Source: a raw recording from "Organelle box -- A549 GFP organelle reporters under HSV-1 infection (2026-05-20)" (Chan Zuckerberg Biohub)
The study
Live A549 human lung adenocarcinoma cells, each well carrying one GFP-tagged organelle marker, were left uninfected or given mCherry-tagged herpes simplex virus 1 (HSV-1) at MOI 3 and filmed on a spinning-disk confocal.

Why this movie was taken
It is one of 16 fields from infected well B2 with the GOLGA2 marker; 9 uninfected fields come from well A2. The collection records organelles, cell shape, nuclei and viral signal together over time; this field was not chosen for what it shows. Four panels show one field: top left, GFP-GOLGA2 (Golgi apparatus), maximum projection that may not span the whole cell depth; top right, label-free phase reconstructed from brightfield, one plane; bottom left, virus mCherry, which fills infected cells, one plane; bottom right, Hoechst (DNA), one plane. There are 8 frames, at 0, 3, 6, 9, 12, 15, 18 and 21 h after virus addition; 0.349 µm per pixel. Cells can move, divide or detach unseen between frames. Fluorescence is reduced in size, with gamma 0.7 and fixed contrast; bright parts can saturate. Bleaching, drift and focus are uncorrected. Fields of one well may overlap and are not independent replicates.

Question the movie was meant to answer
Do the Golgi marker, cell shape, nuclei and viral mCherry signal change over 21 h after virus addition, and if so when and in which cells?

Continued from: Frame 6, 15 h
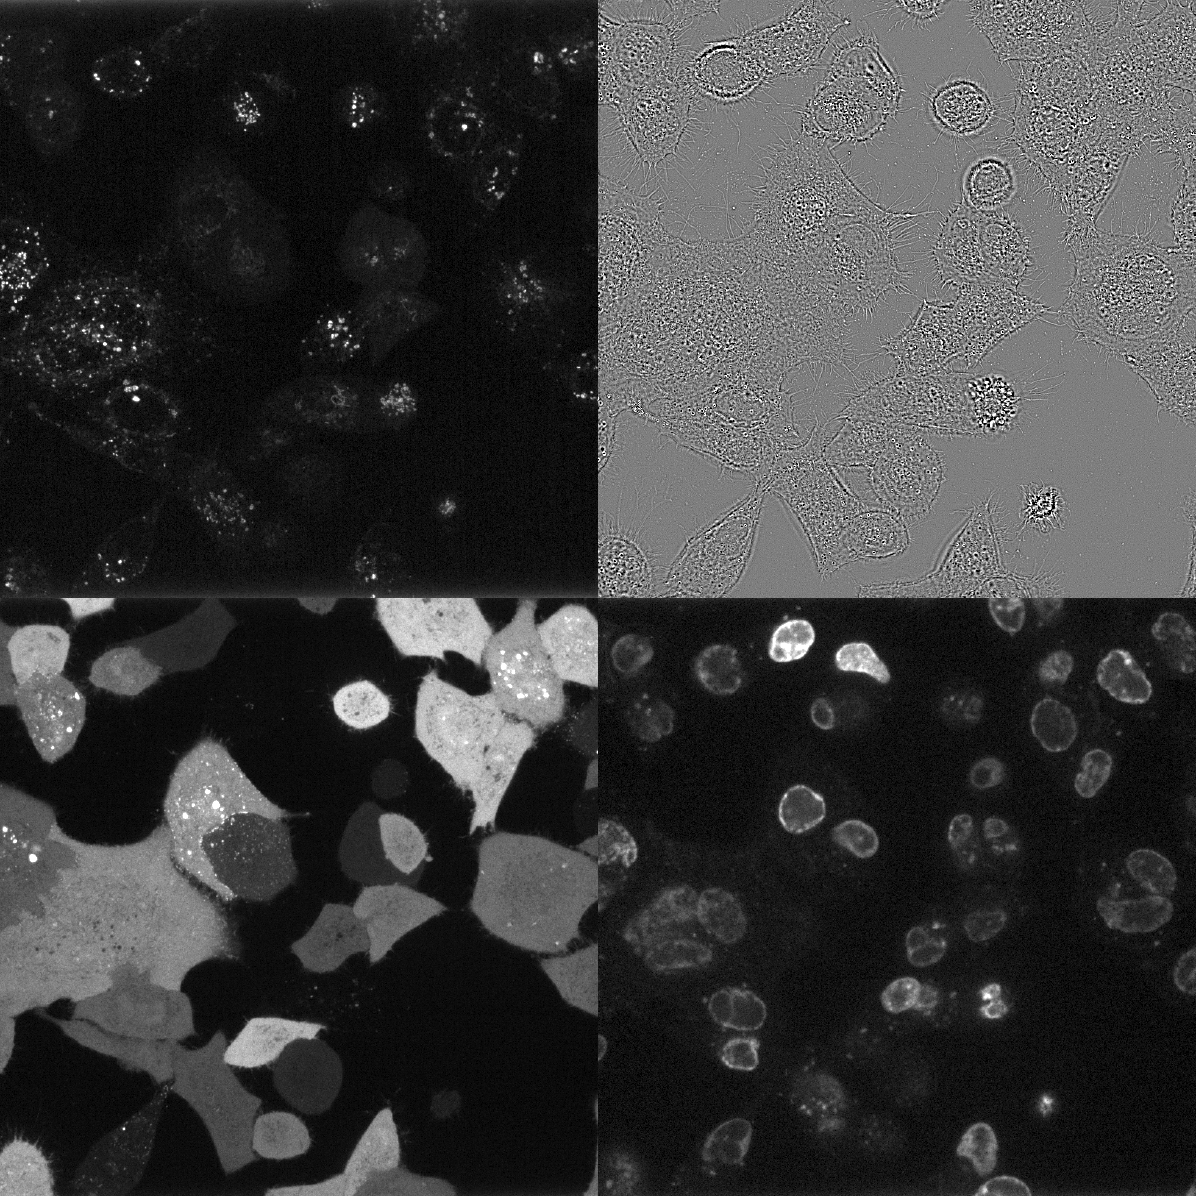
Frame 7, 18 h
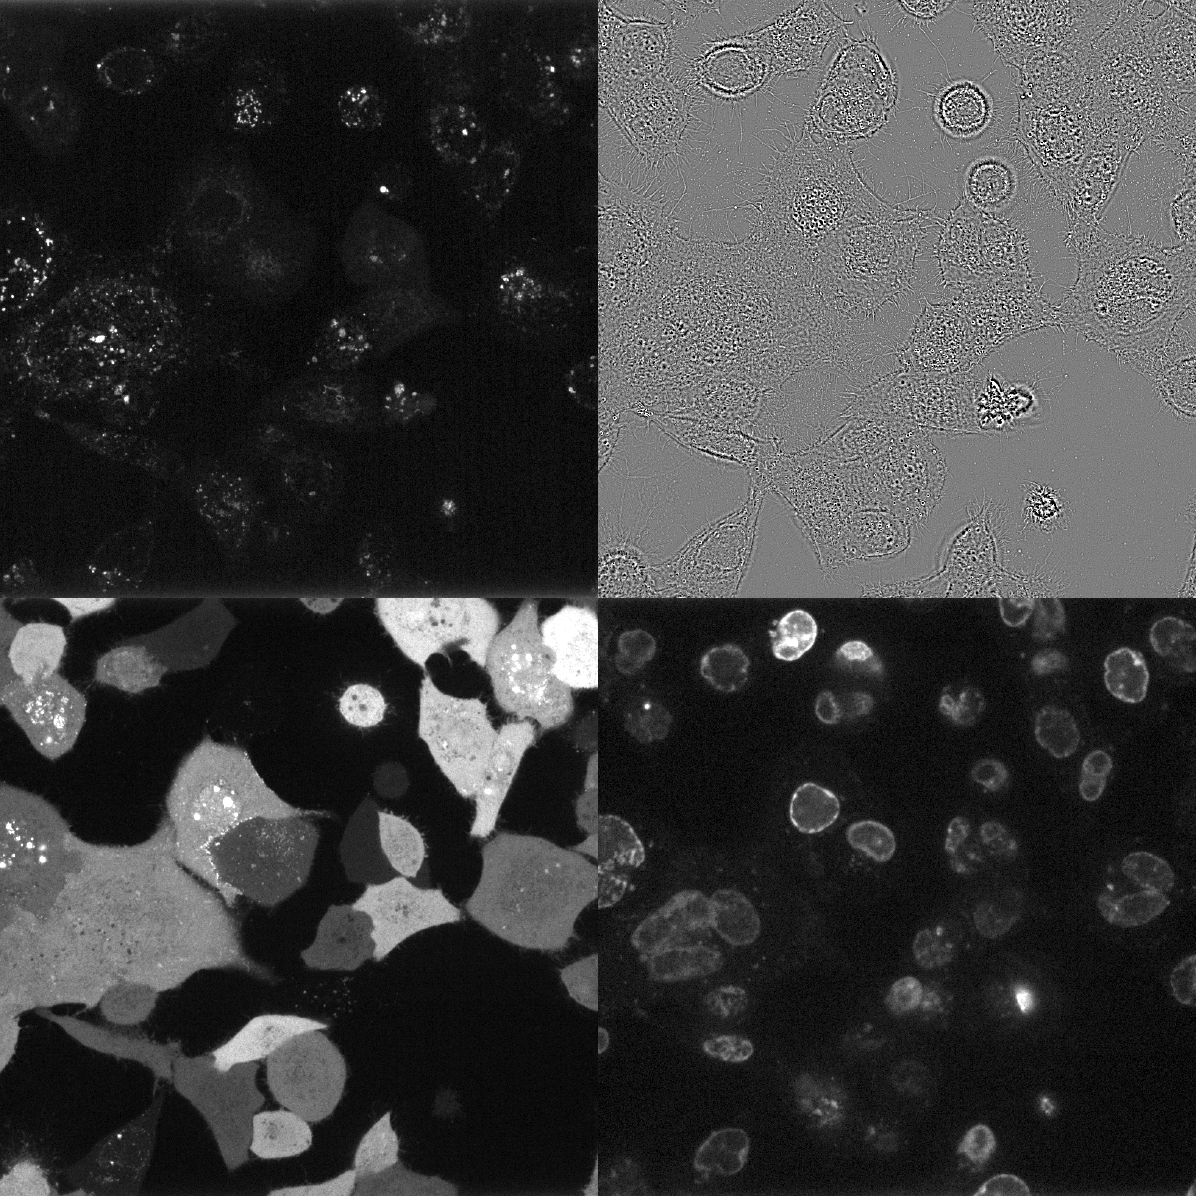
Infection is now advancing more in depth than in number: late starters catch up while older cells remodel. The round neighbour of the bright crescent-shaped cell brightens strongly in mCherry within these 3 h, and a late cell touching the other heavily punctate cell reaches the top of the display range, whereas the tightly rounded cell stays faint, so delayed onset does not guarantee a fast rise. In the punctate cell beside the dimmer late starter, small mCherry puncta become sparse in the cytoplasm and now line most of the contact between the two, extending the row already there at 15 h, with some along a free edge as well. HSV-1 is known to deliver virions to cell junctions for spread (PMC8704881), but without knowing the tagged protein these could also be labelled membranes.

The round, strongly expressing cell shrinks in the imaged plane, its mCherry-free holes become fewer and larger, probably by vacuole merging, and its GOLGA2 pieces now reach around most of the cell, completing a dispersal that has been gradual.

The border between the two neighbours that matched in brightness is sharp again, favouring catch-up over fusion. The mCherry-dark apoptotic body changes shape and its DNA collapses into one intense mass while the adjoining cell stays spread, supporting a separate cell.

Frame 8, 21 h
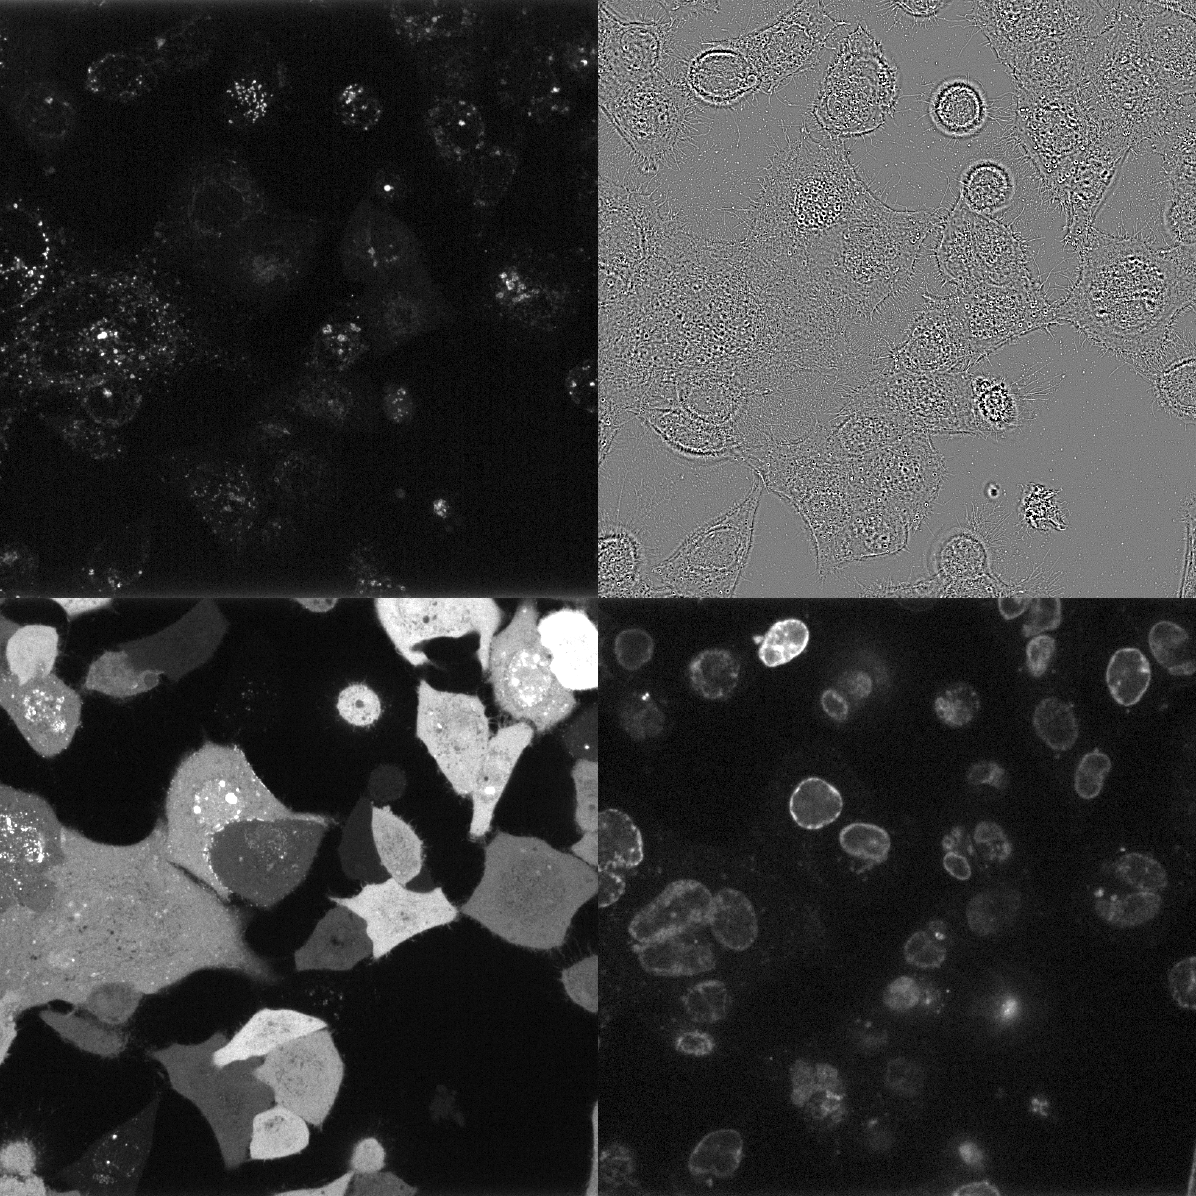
Infected cells mostly persist and keep accumulating viral product at this late stage, with little sign of widespread lysis. The neighbour of the bright crescent-shaped cell brightens again and spreads from round to angular, yet their border stays sharp, further evidence against fusion. The tightly rounded cell does not brighten further, suggesting stalled or restricted expression.

Retraction continues locally: a thin positive cell below the multinucleate one withdraws its long process, and a spindle-shaped cell rounds up, probably through weakened adhesion. In the round, strongly expressing cell, one mCherry-free hole now dominates, consistent with continued vacuole merging. Rimmed nuclei persist.

At least three cells still show little or no diffuse mCherry: one with bright GOLGA2, the elongated one, and a small cell wedged between brightly positive neighbours. The first has GOLGA2 in well-separated puncta, so Golgi scattering does not require strong reporter. Faint mCherry specks in the first two could be internalised virions or debris, or autofluorescent lysosomes. The apoptotic body beside the elongated cell compacts while its Hoechst signal dims and blurs, through DNA breakdown or movement out of focus.

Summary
HSV-1 delivers its genome to the nucleus, where viral expression and DNA replication remodel the host cell. At 0 h the A549 sheet is largely continuous, most marked cells hold a compact GOLGA2 cluster, and mCherry is at background. At 3 h the sheet starts to open and the large multinucleate cell turns faintly positive. Many cells round up by 6 h, partly ahead of detectable reporter.

At 6 h mCherry is clear in a subset, and some positive nuclei show a Hoechst rim around a dim interior, probably chromatin displaced by replication compartments. By 9 to 12 h most cells express reporter, at very different levels, and GOLGA2 is often scattered as puncta. Late starters become positive at 12 to 15 h, and some brighten quickly. mCherry puncta, possibly viral assemblies or labelled membranes, grow in several cells and gather along one cell contact.

By 21 h most infected cells remain attached, some having flattened again. A few cells show little diffuse mCherry, and two bodies with little or no mCherry had died with fragmented DNA, by 6 h and by 15 h.

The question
Yes, all four change, and uninfected fields of another well do not show these changes. Viral signal is clearest: absent at 0 h, faint in the large cell at 3 h, plain in some cells at 6 h and in most by 9 to 12 h, with the positive area levelling off by about 18 h while selected cells still brighten. Three uninfected fields stay mCherry-negative.

Rimmed nuclei appear from 6 h, mostly in positive cells, and approach half of measurable nuclei at 12 h; the same measure finds none in the uninfected fields. The typical connected GOLGA2 patch shrinks from about 30 µm² at 0 h to 17 at 6 h and 5 at 12 h, against roughly 20 to 30 throughout in uninfected fields. Those fields also gain total GOLGA2 area, so bleaching alone is an unlikely cause of the loss. Scattering also occurs in cells with little or no mCherry.

Retraction and rounding (3 to 9 h) track reporter poorly and partly reverse, while uninfected cells divide and fill their gaps. Infection is therefore the likely cause, but with one well per condition a difference between wells remains possible.

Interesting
1. Touching cells keep sharp mCherry differences for hours, as at the crescent-shaped cell's border (15 to 21 h), so cytoplasm is probably not shared. The giant cell's three nuclei already lie together at 0 h, so its multinuclearity probably predates infection. I am fairly confident. A membrane dye and mixed cytoplasmic labels would test fusion.

2. The tightly rounded cell turns faintly positive by 15 h but stalls, and its earlier GOLGA2 spots give way to one bright spot by 18 h. This could mean restricted infection, a low viral dose or a failing cell. Confidence is low. Imaging ICP4, a late viral protein and a viability dye together would distinguish these.

3. The round, strongly expressing cell loses its Golgi cluster gradually: GOLGA2 begins to open by 9 h and reaches around the cell by 18 h. Its chromatin rim is first clear at 12 h, with the nucleus poorly focused at 9 h, so which came first is unresolved. mCherry-free holes appear at 15 h and seem to merge into one. Viral loss of microtubules, known from other work (PMC2882321), or vacuolation stress could contribute. Confidence is moderate for the gradual opening, low for the cause. Labelling microtubules, and blocking viral DNA replication with endosome and lysosome markers, would test it.

